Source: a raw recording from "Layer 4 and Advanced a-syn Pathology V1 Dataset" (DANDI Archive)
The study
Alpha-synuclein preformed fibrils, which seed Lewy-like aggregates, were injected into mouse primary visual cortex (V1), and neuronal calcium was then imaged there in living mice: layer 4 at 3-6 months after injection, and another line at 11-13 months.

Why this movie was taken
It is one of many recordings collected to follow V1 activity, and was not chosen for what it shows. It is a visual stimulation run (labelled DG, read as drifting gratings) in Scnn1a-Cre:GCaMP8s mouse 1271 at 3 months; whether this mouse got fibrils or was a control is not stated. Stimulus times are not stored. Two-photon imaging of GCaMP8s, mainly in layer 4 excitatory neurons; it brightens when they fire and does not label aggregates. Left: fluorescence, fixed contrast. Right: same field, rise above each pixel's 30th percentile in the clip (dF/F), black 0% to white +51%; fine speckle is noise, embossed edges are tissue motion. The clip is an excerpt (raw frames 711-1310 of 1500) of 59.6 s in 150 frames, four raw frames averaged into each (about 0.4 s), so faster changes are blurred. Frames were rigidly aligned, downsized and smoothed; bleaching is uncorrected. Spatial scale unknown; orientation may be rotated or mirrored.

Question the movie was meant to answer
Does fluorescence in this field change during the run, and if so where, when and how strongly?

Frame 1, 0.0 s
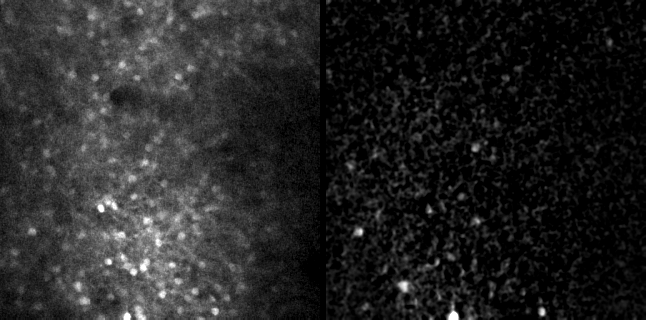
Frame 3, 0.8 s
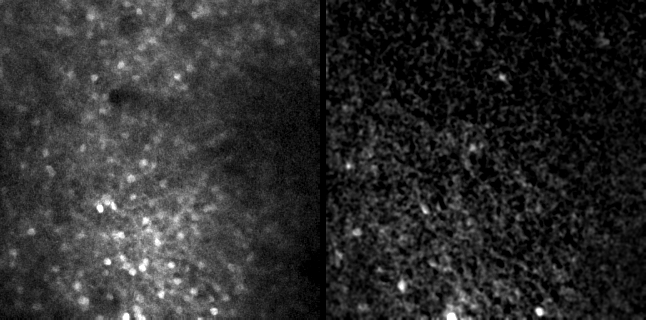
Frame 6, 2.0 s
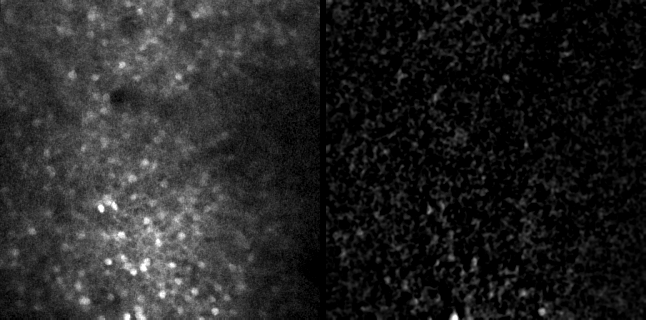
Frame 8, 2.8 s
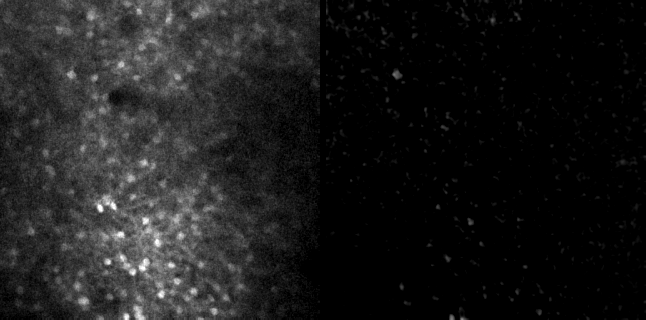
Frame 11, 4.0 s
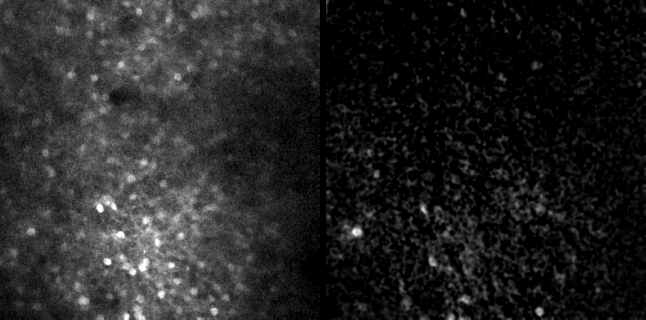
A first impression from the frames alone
Field-wide neuropil calcium rhythm of about 4 s. Seen: the haze collapses near 2.8, 6.4, 10.8, 23, 26.6, 31, 38.8, 43, 46.8, 50.8 and 58.4 s, and the kymograph shows the same dark bands through otherwise empty tissue. Several collapses fall in still periods. My earlier analysis gave a 4.0 s period, carrying about half of the detrended fluctuation, with consistent phase across six runs counted from run start; a later run from this mouse shows almost no rhythm. Inference: a repeated grating cycle drives layer 4 neuropil, and response strength can fade or change with state within one mouse. Blood volume, stimulus-screen light and slow intrinsic oscillation are alternatives, though a rise in proportion to local brightness argues against evenly added light.

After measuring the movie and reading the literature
Field-wide four-second glow follows the recording clock
In five of six recordings, covering all four mice checked, the diffuse glow of visual cortex rises and falls about every 4 seconds at a similar point on each recording's own clock, most likely the ordinary response to a repeating visual stimulus whose timing was not stored.

What cannot be tested comes first: there is no stimulus log, screen-off run or calcium-insensitive channel, so the link to gratings is inferred.

The rhythm itself is real. In mouse 1271 at 3 months, mean fluorescence peaks in power at 4.0 s; a 4-s sinusoid carries 45% of the detrended neuropil signal, amplitude 5.1%, matched by 0 of 500 surrogates. All 11 listed collapses fall at 1.45-2.05 s of a cycle counted from run start, though one trough, near 18-20 s, is nearly missing. The whole field moves together and in-plane motion explains 1%.

The best evidence about cause lies across recordings. Five of six runs, from four of four mice, carry the period, two of them weakly. Their peaks fall between 3.66 and 0.35 s on the run clock (five runs p=0.006; four mice p=0.025). A free-running brain, breathing or arousal rhythm has no reason to do that. Something started with acquisition sets the beat, and in a grating run a 4-s stimulus cycle is the natural reading.

Two other locked causes matter. Screen light would add equal counts; here modulation grows with brightness and extrapolates almost to zero, less cleanly in 1844 and the weak run. A laser or detector gain change would scale everything, and the near-uniform map and equal relative modulation of dark patches resemble that. Against it, soma-scale contrast follows at 0.66 of the mean (0.52-0.81), where simulated gain gives 0.99 and pure haze 0.09. Three of six movies exclude pure gain this way; 1160, 1844 and the weak run do not decide. In the main movie 21 of 287 somata also stay locked after their surround is removed, so 'between somata' is too narrow. Blood volume should be slower and darkening (established knowledge); drops of up to 12% in 0.4 s occur. Axial motion and vessel width were not measured.

The one 4-month run of this mouse shows 1.4%, undetected by power (p=0.16), marginal at the predicted phase (p=0.033). The excerpt's place in the run does not explain this. Different field, state or pathology might; n=1 and treatment unknown, while 1844 at 4 months keeps the rhythm.

The record does not give the stimulus and no source paper was found. Strong neuropil responses to gratings in mouse V1 are published (PMC5519560), as are Scnn1a layer 4 neuropil responses (PMC6971207). What remains is a recovered stimulus cycle, useful for reuse of the dataset but ordinary biology.

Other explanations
1) Laser or detector gain modulation locked to the stimulus (about 8%): predicts proportional, near-uniform change, largely seen. In 3 of 6 movies the contrast ratio interval lies wholly below simulated gain (main 0.66, 16239098 0.66, 1101 0.72); 1160 (1.12, 0.74-2.17), 1844 (0.53, 0.31-0.98 v 0.80) and the weak run (0.96, 0.36-1.93) do not decide. 2) Screen light at the detector (about 3% as main cause): would add equal counts; main intercept 0.43 counts against 7.3 in bright pixels, r=0.996. In 1844 the intercept is 2.5 of 8.9 counts and in the weak run 0.48 of 1.15, so a part may be additive there. 3) Intrinsic oscillation, breathing or arousal rhythm (about 2%): gives no reason for a shared run-clock phase. 4) Visually driven blood volume (about 3%): expected to be slower and darkening (established knowledge); falls of up to 12% in 0.4 s occur. Vessel width not measured. 5) Motion or focus (about 2%): in-plane motion unlocked, structural similarity unlocked (R2 0.02); axial motion not measured directly; a sharpness ratio does lock (R2 0.23), as a brighter haze would make it.

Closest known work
Nearest: PMC5519560 (opened, passages): moving gratings evoke strong, reliable neuropil calcium responses in mouse V1; stimulus-independent neuropil fluctuations are coherent over at least 200 um and depend on brain state. Same: field-wide neuropil response to repeated gratings. Differs: layer 2/3, OGB/GCaMP6s, stimulus times known. PMC6971207 (opened, passages): Scnn1a-Cre layer 4 neuropil responds to phase-reversing gratings and changes with familiarity, opposite to somata. Differs: one-photon endoscopy, no fibrils. PMC7092962 (opened, passages): about 90% of layer 4 neurons respond to gratings. PMC8643497 (opened, passages): striatal fibrils, somatosensory layer 2/3, not this signal. Left as new: only the recovered 4-s run-clock cycle of this dataset, which is a protocol fact rather than biology.

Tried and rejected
Shared trial-by-trial sequence across runs after removing the 4-s cycle: mean r 0.07, p=0.08, not claimed. Rhythm starting only after about 13 s in early clips: too few runs, not claimed. My first draft blamed the weak run partly on its early excerpt; the matched-window test rejected that. Overall contrast slopes of 0.47-0.74 looked like evidence against gain in every movie; the 4-s component alone does not support that in 1160, so the claim was narrowed. A check failed on a library argument and was rerun. Processing: values recovered by inverting display contrast and gamma; dark levels estimated. The left panel, not dF/F, was used, so the 30th-percentile baseline cannot create the rhythm. Averaging four frames could alias faster signals, but a 2.25 Hz signal would be cut to about a tenth (calculation), so would need some 45% amplitude, and an unlocked one would not share phase; aliasing of a faster locked signal is not formally excluded. Excerpt choice cannot set a shared run-clock phase, but may favour active stretches.

